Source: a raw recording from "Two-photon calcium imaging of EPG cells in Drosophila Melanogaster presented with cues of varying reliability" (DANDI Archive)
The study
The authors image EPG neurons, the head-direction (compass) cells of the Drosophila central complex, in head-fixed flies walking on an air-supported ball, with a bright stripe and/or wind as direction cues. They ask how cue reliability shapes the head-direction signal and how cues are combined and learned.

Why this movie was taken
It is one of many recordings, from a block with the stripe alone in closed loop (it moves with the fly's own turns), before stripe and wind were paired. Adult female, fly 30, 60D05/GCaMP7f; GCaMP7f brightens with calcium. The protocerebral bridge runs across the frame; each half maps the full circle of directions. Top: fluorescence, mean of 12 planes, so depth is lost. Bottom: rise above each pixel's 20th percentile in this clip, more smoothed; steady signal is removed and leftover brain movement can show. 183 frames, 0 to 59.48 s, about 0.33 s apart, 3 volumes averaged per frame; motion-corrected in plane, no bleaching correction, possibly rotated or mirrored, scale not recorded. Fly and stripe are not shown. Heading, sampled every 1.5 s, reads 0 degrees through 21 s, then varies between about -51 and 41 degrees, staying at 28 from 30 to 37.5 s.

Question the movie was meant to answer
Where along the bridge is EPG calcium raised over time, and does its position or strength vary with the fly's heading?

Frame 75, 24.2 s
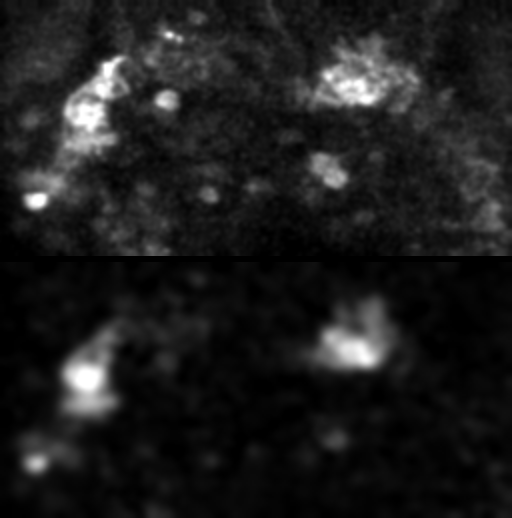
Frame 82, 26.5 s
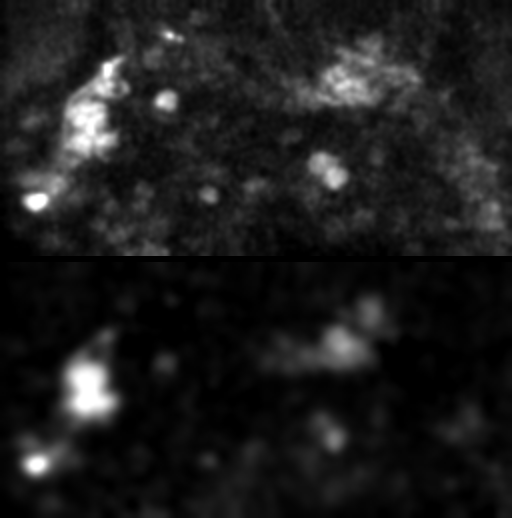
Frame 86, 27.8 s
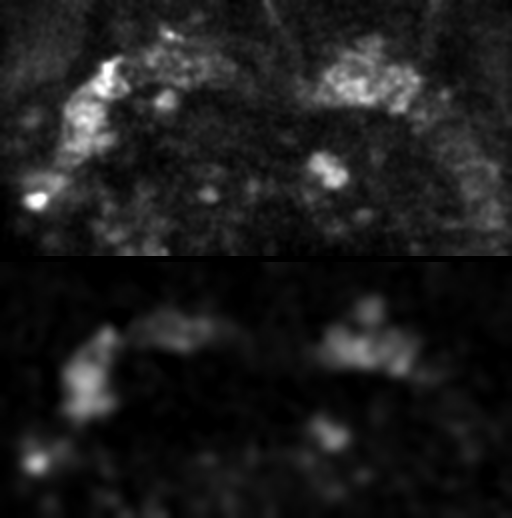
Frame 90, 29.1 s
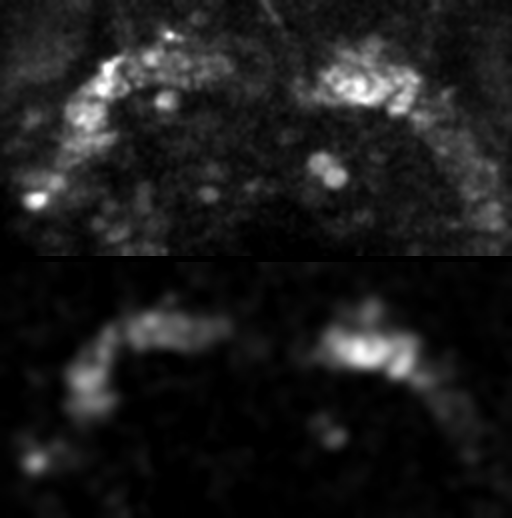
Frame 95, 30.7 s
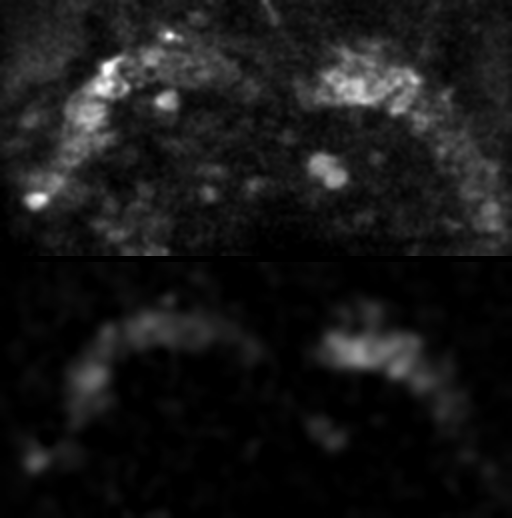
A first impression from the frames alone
The compass bump jumps by more than 100 degrees of the map against the direction expected for the recorded turn. Seen in frames: between 27.5 and 28.1 s calcium appears farther in along one limb and farther out along the other, and reaches a strong new pattern by 29.1 s, in raw fluorescence too. Heading rises by only 11 degrees from 27.0 to 28.5 s, after rising from -33 to 30, and other recordings in the study predict the opposite shift. Established: a stripe-anchored ring should move its bump about as far as the fly turns. Inference: the ring slipped to another offset, perhaps because the stripe was weakly anchored before pairing, or a fast turn fell between heading readings.

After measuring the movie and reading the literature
Fly compass shifts with little recorded turn
Once in one fly, the patch of brain activity that marks heading moved by roughly 50 to 125 degrees of its map within about a second while the sampled heading rose 11 degrees, but heading is known only every 1.5 s, so a missed turn is about as likely as a real slip of the compass.

The deciding tests cannot be run: full-rate ball yaw, stripe position and single planes are absent. What follows is one event in one clip, cause unknown.

Between 27.5 and 28.4 s, EPG activity changes in both halves of the bridge: the left inner arch rises while the left middle site dims, and the right patch spreads outward. The change is about 22 resting SDs in each limb, and the limbs pair in bridge order. In-plane position is steady. Plane averaging could hide depth motion, and a soma dip at 28.4 s shows some; but the rise comes first, lasts seconds, and is absent at 2 of 5 such dips.

The size depends on processing. Against a recorded +11 degrees, the decoded step is 53, 106 or 125, so the mismatch exceeds 90 degrees in 2 of 3 decodes; in the raw-rise decode an earlier step in this clip has a larger mismatch. The old left site re-brightens, so the new state is broad or partly double. Three-volume averaging and indicator decay could turn a fast slide into an apparent jump, so I do not claim a jump.

The new state did not last: 0 of 16 frames at 28.2-33.5 s are nearer the old pattern, 3 of 8 at 33.5-36 s, 1 of 6 while dim, and 6 of 8 at 38.4-41 s. A lasting slip is not supported, and return during the flat heading is only partial.

Excluding dim frames, none of five other movies has a 1.5 s mismatch above 90 degrees. Without that cut, 1-2 of 5 do, both stripe-alone flies, and one does with 3 s steps in dF/F. In all five the bump follows heading; in this clip correlation is about zero, including outside the event and at several lags. This fits poor anchoring in this minute, but equally heading data that are too sparse or wrong. Sampled swings of 66 and 63 degrees just before, and tissue dips with smaller bump swings, support a missed turn. Displaced activity lasting 5 s with heading at 28 speaks against a there-and-back turn, not against a tracking error. I put the two at about 45 per cent each.

The excerpt was chosen as the stretch with most turning among three, so it favours fast turns and cannot give a rate. The nearest paper opened is the source, PMC12321575, which reports offset variability by block and fly and better accuracy with paired cues; passages read do not describe this event. Drift and larger shifts of the EPG offset are known in darkness. This is a modest example of known instability at most. Full-rate yaw and stripe position, already recorded by the authors, would settle it.

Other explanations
1. Unsampled or mis-tracked turn (ball slip, tracking error, or a turn within 1.5 s), about 45 per cent. For: large heading swings just before; 3 of 5 tissue dips accompany bump swings of the same sense; tracking is poor through the clip. Against: a there-and-back turn should restore the bump by 28.5 s, yet 0 of 16 frames at 28.2-33.5 s are nearer the old pattern. A tracking error or slip is not excluded.
2. Depth motion as the whole cause, about 5 per cent. For: dip at 28.4 s; planes are averaged. Against: the rise precedes the dip and lasts seconds, is coherent in both limbs, and 2 of 5 dips give no arch rise.
3. Decode or display artefact, about 5 per cent for the change (raw values show it), much higher for any size above 100 degrees.
4. Lasting slip to a new offset within this clip: not supported, as 6 of 8 frames at 38.4-41 s are nearer the old pattern.

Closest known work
Nearest, opened: PMC12321575, the source paper. Same flies and measure; offset variability is reported as block statistics. Left as new is only one event in one clip, with cause unknown.
PMC5440168 (opened in passages): EPG vector follows heading in darkness with drift and larger low-frequency shifts; here a stripe is on and the change takes about 1 s.
PMC12724720 (opened in passages): offset variable in darkness, steadier with a cue, a small subset of flies remap.
PMC10881393 (opened in passages): idiosyncratic offsets, bump moves after imposed 90 degree bar jumps; here no jump is recorded.
PMC5328262 (opened in passages): says offsets persist for minutes and can shift between experiments.
PMC10060160 (not opened; abstract): mammalian head-direction drift.
PMC4704792 and PMC7753972, ids tried from memory, were unavailable.

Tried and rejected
- Clock shift: no lag from -6 to +6 s beats the no-heading offset consistency in this clip (0.71 against 0.71).
- Local tracking at 22-27.6 s: r changes from -0.44 at lag 0 to +0.68 at lag 0.9 s, the wrong sign, so it cannot be used to predict the event.
- Cross-fade rather than slide: old plus new pattern fits frame 86 with residual 0.063, against 0.19 for the best single shifted old pattern and 0.11 for the best smeared slide. But the new pattern comes from the data two frames later, so it has an advantage; 0.33 s averaging and indicator decay can also make a slide look like this. Not claimed.
- Full return by 35 s, stated in my first draft: narrowed, since only 3 of 8 frames there are nearer the old pattern.
- Decay time as proof of sustained activity: weak, see above.
- A a check decode suggesting 145 degrees or more: boosts weak glomeruli, not used.

